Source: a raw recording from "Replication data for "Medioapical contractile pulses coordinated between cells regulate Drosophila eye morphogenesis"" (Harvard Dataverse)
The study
The authors film the apical surface of the retina in intact living Drosophila pupae, through the opened pupal case, during lattice remodelling. Across the deposit they image F-actin, myosin II and Rho1 regulation, in wild-type eyes, after laser ablation, and in eyes overexpressing Rho1.

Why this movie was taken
It is one of three eyes listed with Rho1 overexpression (per the paper, transient, with GAL4/GAL80ts; induction time not given) and AniRBD-GFP (grey), the Rho-binding domain of Anillin, a sensor of active Rho1. The deposit has no unperturbed control for this sensor. Each ommatidium has four cone cells and two primary pigment cells, framed by secondary and tertiary lattice cells and bristles; nothing is labelled in the frames. Single panel, 63x confocal, 0.086 µm per pixel, 150 frames about 8.2 s apart, about 20.5 min. Age is not in the file (the paper's measurements are at 28 h after puparium formation). No stimulus during recording is listed. One plane per time point, probably a projection of a thin apical stack. The brightest spots are clipped, and brightness may change with bleaching or focus.

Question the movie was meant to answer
Where is the active-Rho1 sensor found across the apical surface when Rho1 is overexpressed, and does its distribution or intensity change over time?

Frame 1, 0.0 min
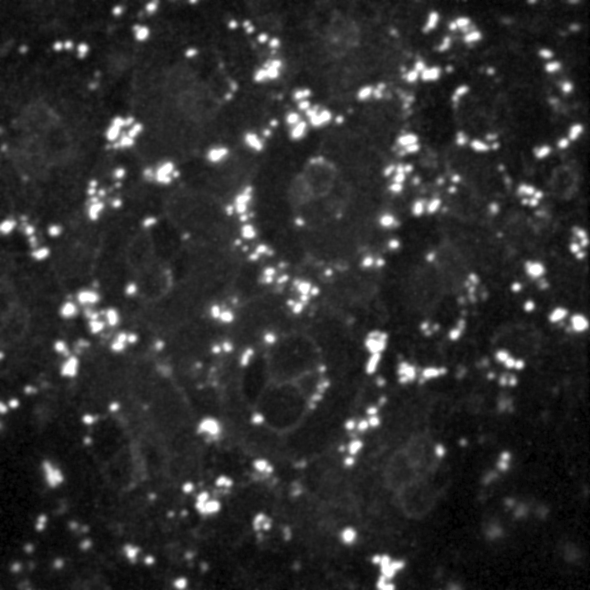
The pupal retina is a single epithelium in which each ommatidium has four cone cells wrapped by two primary pigment cells, with secondary and tertiary lattice cells and bristles shared between neighbouring units. During remodelling the cells adjust their apical contacts and areas through adherens junctions and actomyosin. In epithelia generally, Rho1-GTP activates Rho kinase, and so myosin II, and the formin Diaphanous, which builds actin. Normal tissue confines this activity in space and time. Here Rho1 is in excess, so the question is whether its active form spreads, concentrates or pulses. AniRBD-GFP binds active Rho1, so its local enrichment reports activity, though expression level and trapping in aggregates or vesicles can also shape the signal.

At the start, the sensor is very uneven. Intense, often clipped puncta, single or clustered, form broken arcs around the ommatidia, roughly where primary cells meet the lattice and within the lattice itself. Cone cells show only faint outlines, clearest in one central ommatidium where a few rounded cells adjoin, and the broad primary cell surfaces carry a weak diffuse signal. The puncta may be cortical Rho1 foci, but their compact, grape-like clustering equally suggests endosomes or sensor aggregates. One frame, without an unperturbed control, cannot separate these or attribute them to overexpression.

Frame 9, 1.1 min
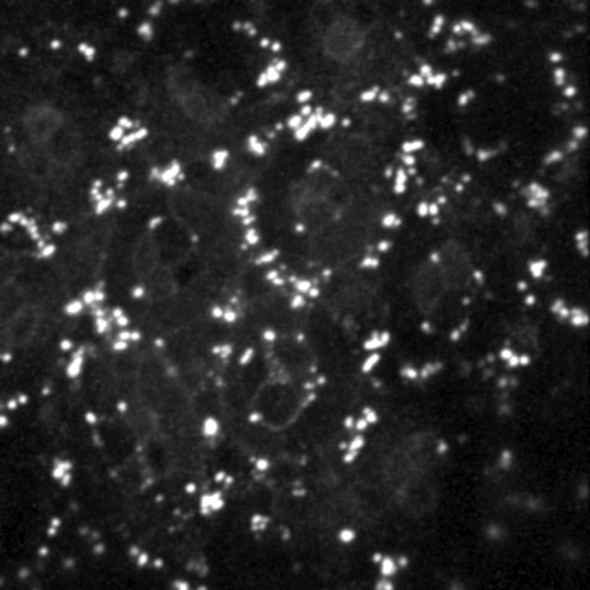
In the lower cone-cell group, the active-Rho1 sensor gathers on the contour of one cone cell while the contour of its neighbour breaks up. The lower cell's rim brightens by about a quarter as its diameter falls slightly, from about 4.2 to 3.9 µm. From about 0.7 min the upper cell's smooth outline gives way to granules crowded at the contact between the two. Average signal across the field falls by about 17% meanwhile, so the brighter rim is local, whereas the weaker outlines elsewhere could be focus or bleaching. Rho1-driven cortical tension could round and shrink a cone cell in this way, but over one minute the size change is small.

In the lattice the sensor-rich bodies persist but are mobile: most clusters keep their places while their members shuffle. To the right of the lower cone-cell group, a joined pair separates into two short rods, and beside the cone cells of the ommatidium farther right a loose bunch thins to a few spots. Discrete bodies that keep their identity while jostling fit vesicles or sensor aggregates held in a confined region of cytoplasm. This is still a guess without a membrane or endosome marker.

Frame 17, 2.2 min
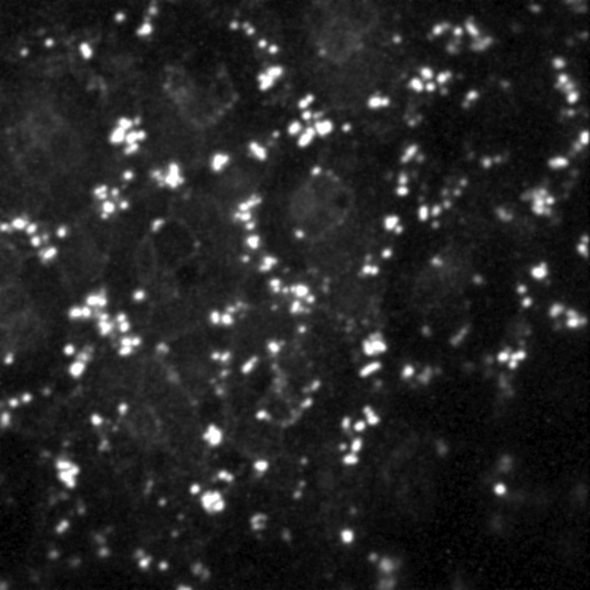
The lower cone cell continues to shrink while gaining sensor. Its contour narrows from about 3.9 to 3.3 µm and its rim brightens by roughly a quarter again, then breaks into beads from about 1.9 min, while the granules left by its upper neighbour gather into a streak. Field brightness falls by about 9% over the same minute, so this is not a general brightening. A smaller outline with more sensor and a granular rim is what cortical Rho1 activation with contraction of one cell would give; a tapered cell sinking through the imaged layer could also look smaller, but would not obviously gain sensor.

Cone outlines strengthen in the upper-left ommatidium and fade in the one right of centre. With no size change measured there, shifting depth remains a fair explanation.

In the lattice, the elongated bodies of a tight cluster above the central ommatidium pull apart into a rosette, mostly in the last half-minute, while the neighbouring cluster stays compact. The arc around the central ommatidium keeps its diameter, so the shrinking is confined to single cone cells. Tethered vesicles or aggregates remain the likelier reading for the lattice bodies.

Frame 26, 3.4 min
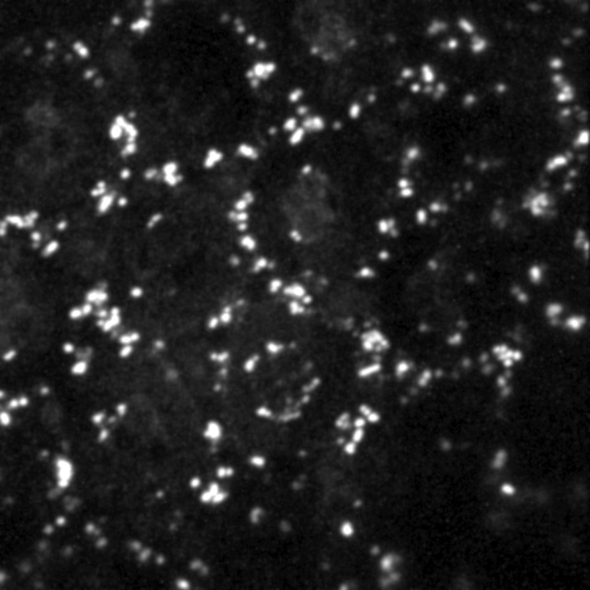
The lower cone-cell group ends its change: the beaded contour and inner granules of the shrunken lower cell merge into a row of bright beads along its lower rim, and the contact with its neighbour is lost. The sensor that had spread around a smooth outline is now held in a few foci, so active Rho1, or sensor left behind by it, appears to condense as the contour closes. Those beads then hardly move, which suggests attachment near the cell edge.

In the central ommatidium, the cone-cell group looks notched on one side as a sensor-poor interior opens there. Its two edge puncta stay about 5.6 µm apart and the surrounding arc barely changes, so this is not contraction of the whole group. Outlines at upper left fade, and average signal across the field drops by about 17%, most in the upper half, as expected from focus drift or bleaching.

In the lattice, a doublet up and right of the central ommatidium comes apart at about 3.0 min and stays separate, the nearby rosette loosens, and a clump at the lower left packs into a compact bar. Separation without loss of identity again favours tethered vesicles or aggregates.

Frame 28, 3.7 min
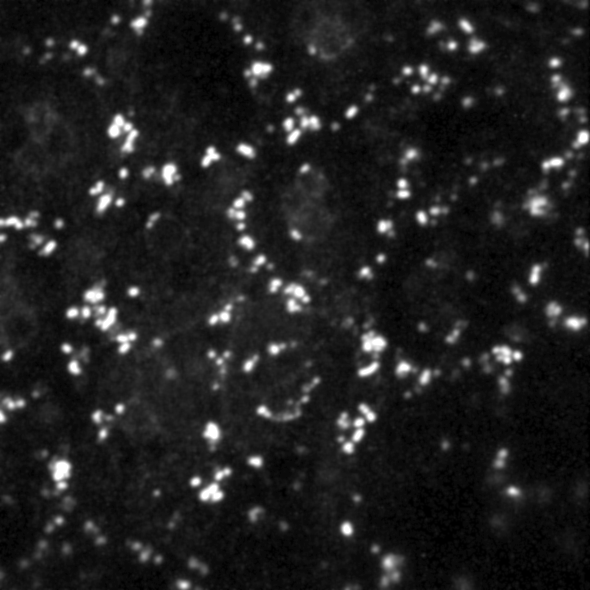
The sensor-rich bodies go on rearranging within their territories over these 16 seconds, with no tissue-wide rise or fall in active-Rho1 signal. Left of the lower cone pair, a short bar of touching bodies opens into a V of separate spots. In the lattice at upper right, a bunched cluster spreads into a loose ring, while the compact bar at lower left rounds up with a small body just beneath it. Such quick changes in packing still fit clustered vesicles or aggregates better than Rho1 pulses.

Cone-cell outlines return in several ommatidia together: rounded rims reappear in the central group, in the one above it and faintly in the left-hand units. Recovery this fast in separate ommatidia supports a shifting optical plane, so their earlier fading probably was not loss of cortical active Rho1. The lower cone pair's beaded rim now reads as a more continuous arc, consistent with sensor along the cell edge, though the same shift could reveal it.

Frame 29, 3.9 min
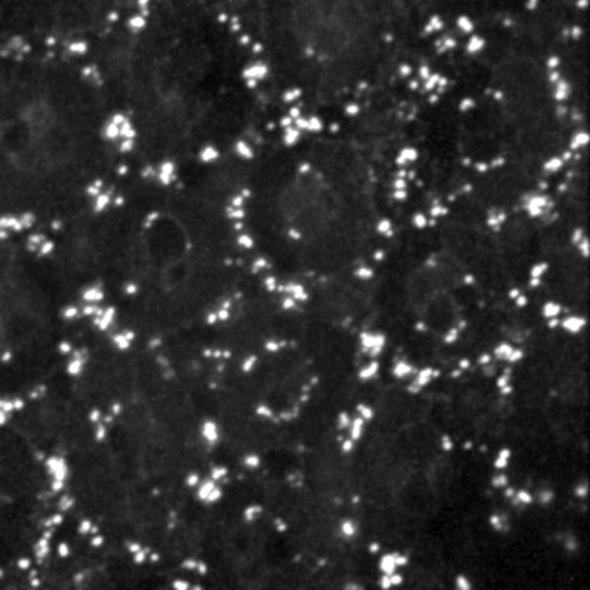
The active-Rho1 sensor becomes brighter across the whole field between two consecutive frames, about 8 seconds apart. Mean signal rises about 1.6-fold, the count of resolvable bodies rises by roughly a third, and bodies not seen just before appear together along the right and lower edges and at upper right. Rho1 signalling is unlikely to rise in every cell and create dozens of bodies at once in a single step, so the sample was probably refocused or the recording interrupted, and brightness before and after this point cannot be compared as biology.

The change in layer also explains the cone cells: thin rims sharpen in the ommatidia left and right of centre just as rims blur in the central and uppermost groups.

The broad pattern survives the step. Bodies still ring the ommatidia and fill the lattice, and the V left of the lower cone group straightens into a row of three separate bodies while the large cluster below resolves into two parallel rods. Some of that may simply be the new view, so it adds little about movement.

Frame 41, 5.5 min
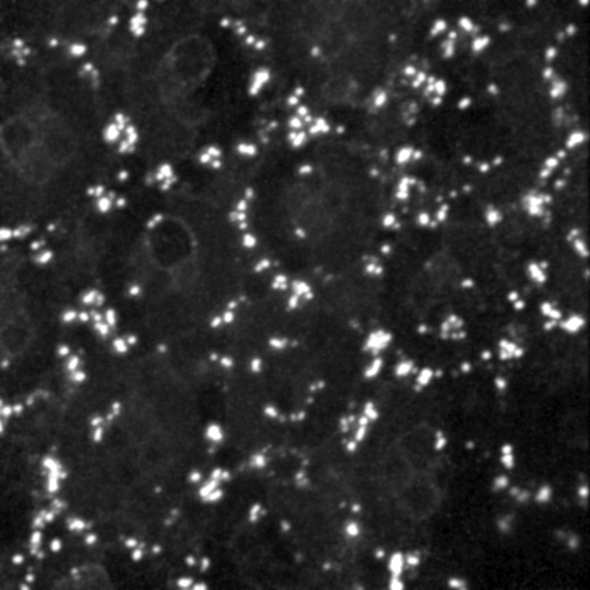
Two cone cells in different ommatidia now change in opposite ways. Right of centre, the lower cone cell's contour closes in from about 3.0 to 2.1 µm by 5.0 min as its rim brightens by about half; it then disappears into the bodies beside it, which by 5.5 min form a small rosette. Left of centre, a cone cell keeps a broad outline of about 4.2 µm while its rim brightens by about a third after 4.4 min. The field as a whole dims slightly, so both gains are local. The first looks like cortical active Rho1 rising as a single cell contracts, with its sensor collecting into puncta; the second shows that a brighter rim need not mean a smaller cell at that moment. Depth could contribute, since rims also appear at upper left and lower right.

In the lattice, a compact body left of the central ommatidium opens into several spots by 5.2 min, and a hollow ring of dim spots forms above and right of the central arc from about 4.7 min, then loses its shape. Vesicles or aggregates fit these. The central group's edge puncta stay about 5.6 µm apart and its arc keeps its diameter.

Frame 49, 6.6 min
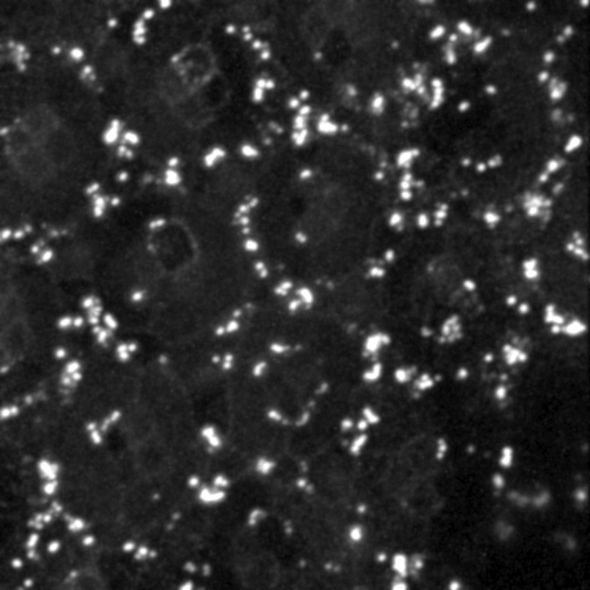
In the upper-left ommatidium a cone cell gathers the active-Rho1 sensor on its contour and starts to shrink. Its rim roughly doubles in brightness between 6.0 and 6.6 min, granules form along it and inside it, and its diameter falls from about 2.6 to 2.3 µm, while the field dims by about 6%. The sensor-rich cell left of centre begins to bead along one side and narrows only slightly, to about 4.0 µm. A local gain with shrinking in one cell, out of step with its neighbours, fits cell-by-cell Rho1 activation better than the whole section moving.

The central cone group shows a rounded outline around 5.9–6.1 min and then a dark, sensor-poor interior on its left side. Its two edge puncta stay about 5.5 µm apart, so that group is not contracting as a whole.

In the lattice, a joined pair on the lower left of the central arc keeps its slant until about 6.2 min and swings to the opposite slant by 6.6 min; a trio packs into a bar, and the large cluster at upper left opens. A pair turning as a unit fits tethered vesicles or aggregates.

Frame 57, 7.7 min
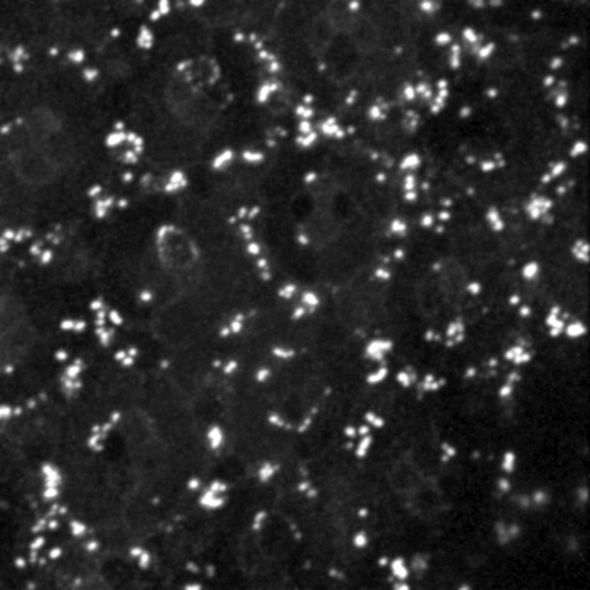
The cone cell left of centre contracts as the active-Rho1 sensor builds up on it. Its contour narrows from about 4.0 to 3.0 µm, nearly all after 7.0 min, its rim brightens by about 60%, and granules fill the shrinking interior; the field dims by about 7% meanwhile. In upper left, the cell that had begun the same change breaks into two bright arcs and separate puncta, while the cell touching it shows a rim near 7.0–7.2 min that quickly collapses to a punctum. Neighbours take their turns within a minute of each other, which suggests that each cone cell activates Rho1 and contracts on its own schedule. Crowding of sensor on a shorter contour explains part of the brightening.

In the central cone group, a second sensor-poor interior opens on the right from 7.3 min, facing the one on the left, with a narrow waist between them by 7.6 min. These are probably two cone-cell interiors. The edge puncta stay about 5.4 µm apart.

In the lattice, the upper-left cluster opens into a horseshoe and a compact body above the central arc resolves into several, again fitting clustered vesicles or aggregates.

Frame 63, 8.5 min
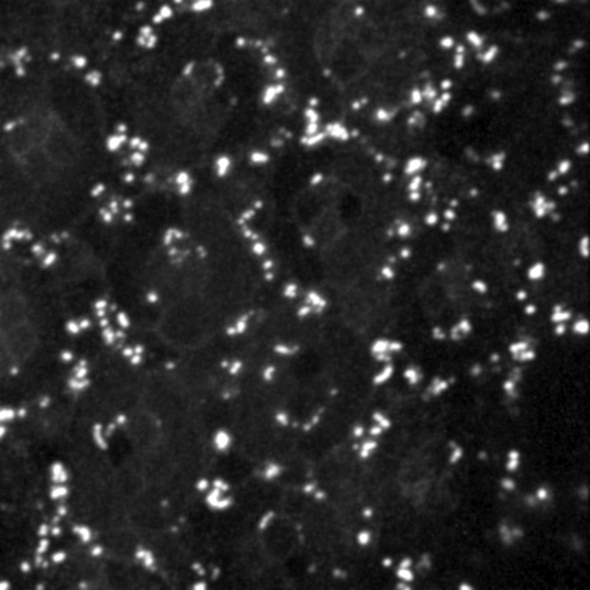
The cone cell left of centre finishes contracting and its contour breaks up. It falls from about 3.0 to 2.4 µm by 8.3 min, its right side opens, and the sensor is left as a bright upper arc with a few separate bodies below. Active Rho1, or sensor that it had recruited, thus ends concentrated in foci rather than spread around the edge. In the upper-left group the inner granules fade and two short bright arcs remain. Foci left after contraction could be cortical patches, internalised membrane or aggregates; nothing in this movie separates these.

In the central cone group, the older, left-hand sensor-poor interior fills in while the newer, right-hand one darkens, and thin rounded contours return. The two edge puncta stay about 5.3 µm apart, so this exchange happens without contraction of the whole group.

Lattice bodies keep repacking: a compact cluster above the left-of-centre group opens into a rosette, the slanted pair above the central arc turns upright, and a short row at upper right bunches, again fitting tethered vesicles or aggregates.

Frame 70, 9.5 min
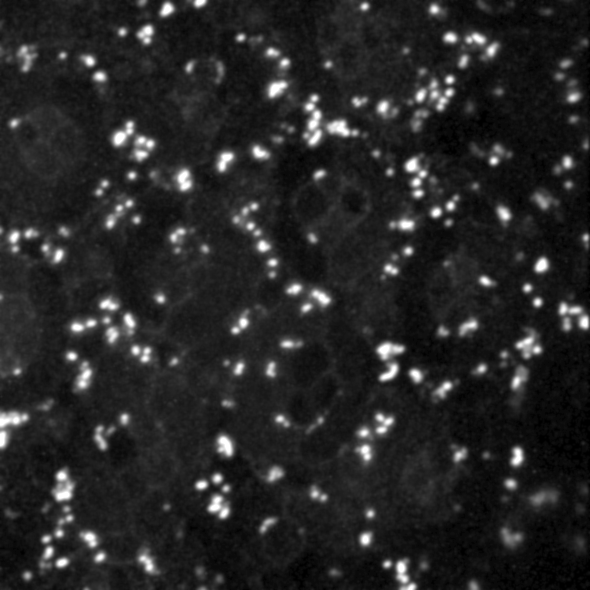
In the central ommatidium, two cone cells open out side by side. The left-hand sensor-poor interior returns and enlarges, and by about 9.4–9.5 min a thin sensor-bearing rim encloses it and another begins to enclose the right-hand one. The left cell is then about 3.3 µm across. The hollows are therefore probably cone-cell interiors, seen as the cells widen or as the section reaches them. In the lower group, dark interiors and a faint contact line reappear while the beads along the rim stay put, so the earlier break-up of that contour was reversible, as expected if cone cells contract and then re-expand. Signal falls by about 8% overall and most at upper right, where clusters blur, so depth changes there too.

The bodies keep repacking. The compact crescent in the lower lattice opens into a loose ring of separate bodies by 9.1 min, while a round body right of the central group becomes a short bar. The edge puncta of the central group stay 5.3–5.5 µm apart, so the whole group neither contracts nor spreads, and tethered vesicles or aggregates still fit the lattice bodies best.

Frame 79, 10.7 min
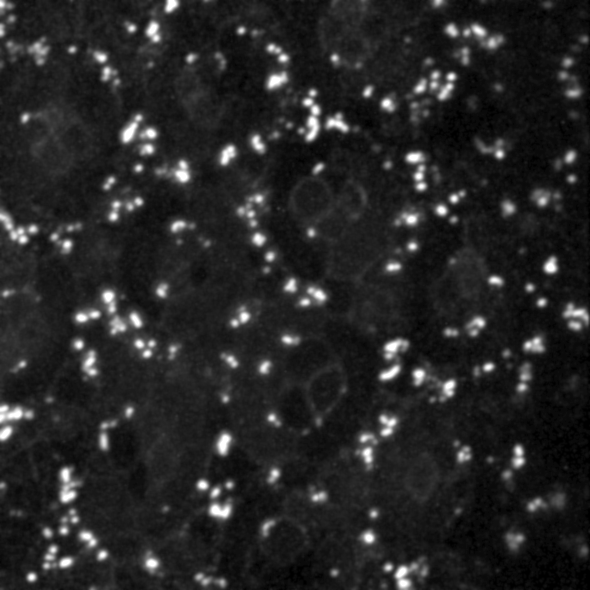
Several cone cells are now broad and smoothly outlined by the sensor, each at its own stage. In the central group the left cell holds a complete ring of about 3.4 µm with a dim rim, while the edge of the right cell brightens by roughly half into a beaded crescent around 10.2 min and fades again by 10.7 min. The lower group's contacts sharpen until one cell of about 3.1 µm is enclosed and at least three profiles meet, so the "lower cone pair" is probably part of the usual four-cell group. A ring also appears in the lowest ommatidium, and contacts emerge at upper left. Neighbours in one group differ, so a single shift in depth cannot explain all of this; it could still help the contacts appear. Wide, thin rims fit relaxed cone cells with modest cortical Rho1 activity.

The lattice left of centre and the left side of the central arc move slightly toward each other, narrowing the unit between, while the central arc does not shrink. Local deformation or animal movement could explain this. Bodies still repack: a flat pair in the left lattice turns upright by 10.2 min, again suggesting tethered vesicles or aggregates.

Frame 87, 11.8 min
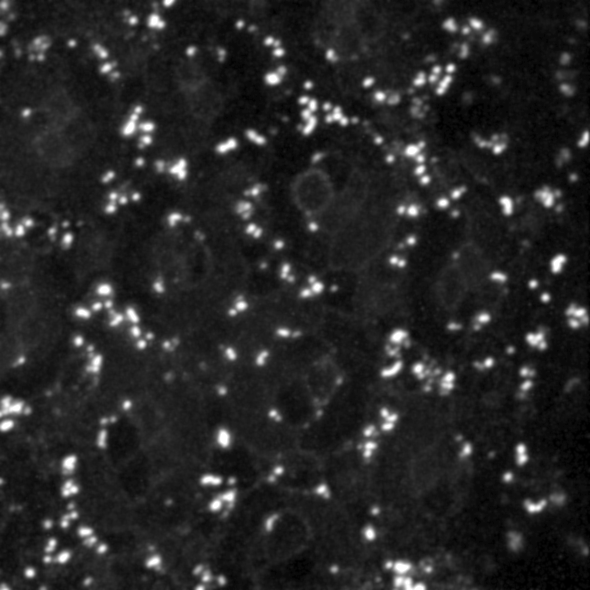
The left cone cell of the central group gains active-Rho1 sensor on its contour before it changes size. Its rim brightens by about half, mostly after 11.5 min, at an almost constant diameter of 3.2–3.4 µm, and its two edge puncta sit about 5.9 µm apart. Field brightness is flat over this interval, so the gain is local and not a focus or bleaching effect. Rho1 rising at the cortex first, with tension yet to act, could look like this, but so could the contour moving fully into the section. The right-hand rim beside it fades early.

In the lower group the enclosed cell follows a related course: its smooth rim brightens by about 40% and becomes beaded from 11.6 min as the cell narrows slightly, to about 2.9 µm. A faint contour also appears left of centre.

The sensor-rich bodies keep repacking. Two elongated bodies between the left-of-centre and central ommatidia gradually turn flatter, and by 11.7 min a round body along the central arc resolves into a pair. Slow turning without loss of identity again suggests tethered vesicles or aggregates.

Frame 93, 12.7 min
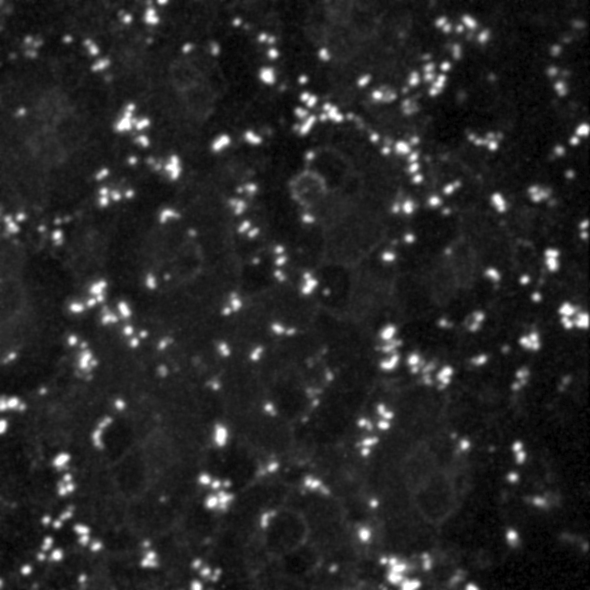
The left cone cell of the central group contracts while the active-Rho1 sensor keeps rising on it. Its contour narrows from about 3.2 to 2.6 µm, roughly a third less area, and its rim brightens by about three-quarters and becomes granular, with signal gathering inside. The two puncta at its ends draw in from about 5.9 to 5.4 µm. Field brightness is unchanged and the surrounding arc keeps its diameter to within a few percent, so the change belongs to this cell. The touching cone cell above it opens from about 1.3 to 2.0 µm as it shrinks, as if taking up the space; a simple shift in depth would not readily make neighbours change oppositely. Cortical Rho1 recruiting myosin is therefore the likelier cause, though this movie does not show myosin.

The enclosed cell of the lower group behaves alike, narrowing to about 2.65 µm by 12.4 min before its bright rim breaks into separate beads. Cone contours emerge in the lower-right ommatidium.

The lattice bodies keep repacking. Near the right edge, a slanted pair turns upright by about 12.2 min; below the cone cells right of centre, a compact cluster opens into a small ring. Such rearrangement still suggests tethered vesicles or aggregates.

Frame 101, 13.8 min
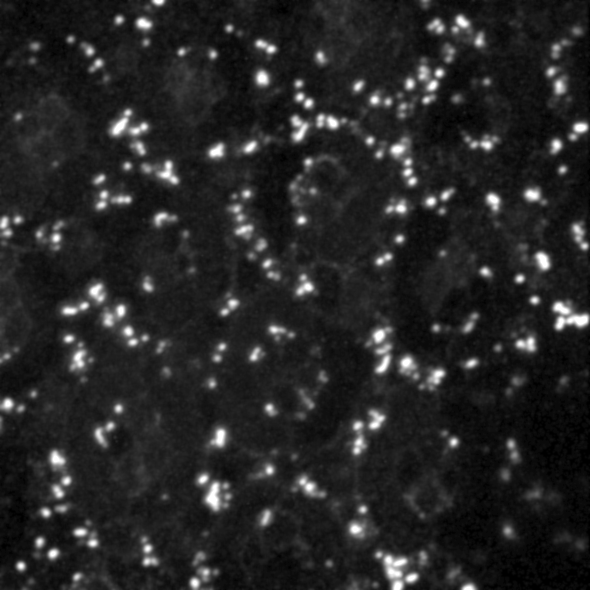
The left cone cell of the central group completes its contraction and its contour breaks up. The ring narrows from about 2.6 to 1.9 µm by 13.4 min, sensor on it peaks at 13.2–13.5 min at about twice its 11.8 min level, and by 13.8 min it has split into a few puncta along its left side. The edge puncta draw in further, to about 5.0 µm, while the surrounding arc does not close in. Over about two minutes a single cone cell has thus lost most of its apical outline as active-Rho1 sensor accumulated, which fits a Rho1-driven pulse of contraction ending in condensed foci. In the Drosophila germband, Rho1-GTP likewise pulses with contracting actomyosin (PMC7043108). The cone cell beside it now brightens along its own upper arc.

At lower right, another cone-cell ring brightens, widens to about 3.1 µm near 13.2 min and narrows to 2.6 µm by 13.8 min as it becomes granular, out of step with the central one.

The lattice bodies keep repacking. The small ring below the cone cells right of centre collapses into a slanted bar by 13.2 min, a lobed cluster farther right compacts, and loose groups left of the central cone cells align into a chain. Reversible packing again suggests tethered vesicles or aggregates.

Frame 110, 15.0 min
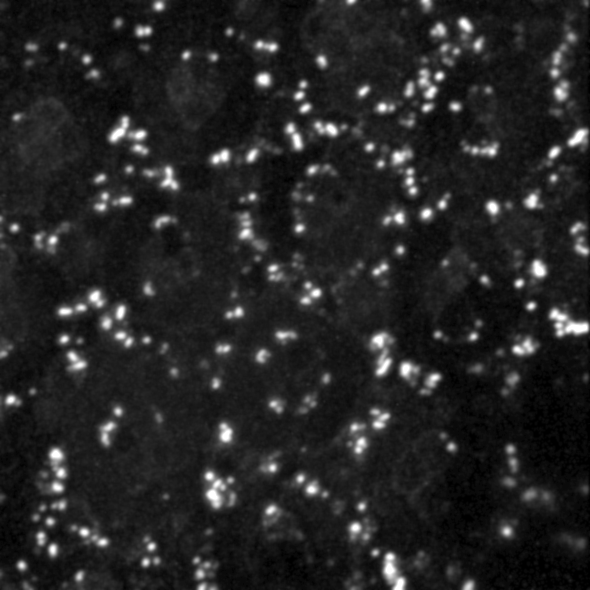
In the central ommatidium, a second cone cell now follows the first. The thin bright arc around the upper sensor-poor interior closes in and condenses by about 14.3–14.6 min into a short row of puncta along its upper edge, much as its left neighbour broke into puncta. The two puncta flanking the left cell stop approaching and stay about 5.0–5.1 µm apart, so the shortening is held rather than relaxed, while the surrounding arc does not close in. Contraction passing from one cone cell to the next would fit locally timed Rho1 activity.

Elsewhere the lower-right granular ring fades by nearly half at a steady 2.5–2.6 µm, so that loss shows no further contraction and may be depth. Diffuse cone-cell patches become better defined at upper left and right of centre. Below the central group, a faint smooth contour gives way to a line of dim beads, which could be small cortical foci or vesicles at a cell contact.

The lattice bodies keep repacking. The slanted bar below the cone cells right of centre parts into two bodies from 14.3 min, the chain left of the central cone cells breaks into clumps, and the cluster below them opens into a rosette. Repeated joining and parting at one site again suggests tethered vesicles or aggregates.

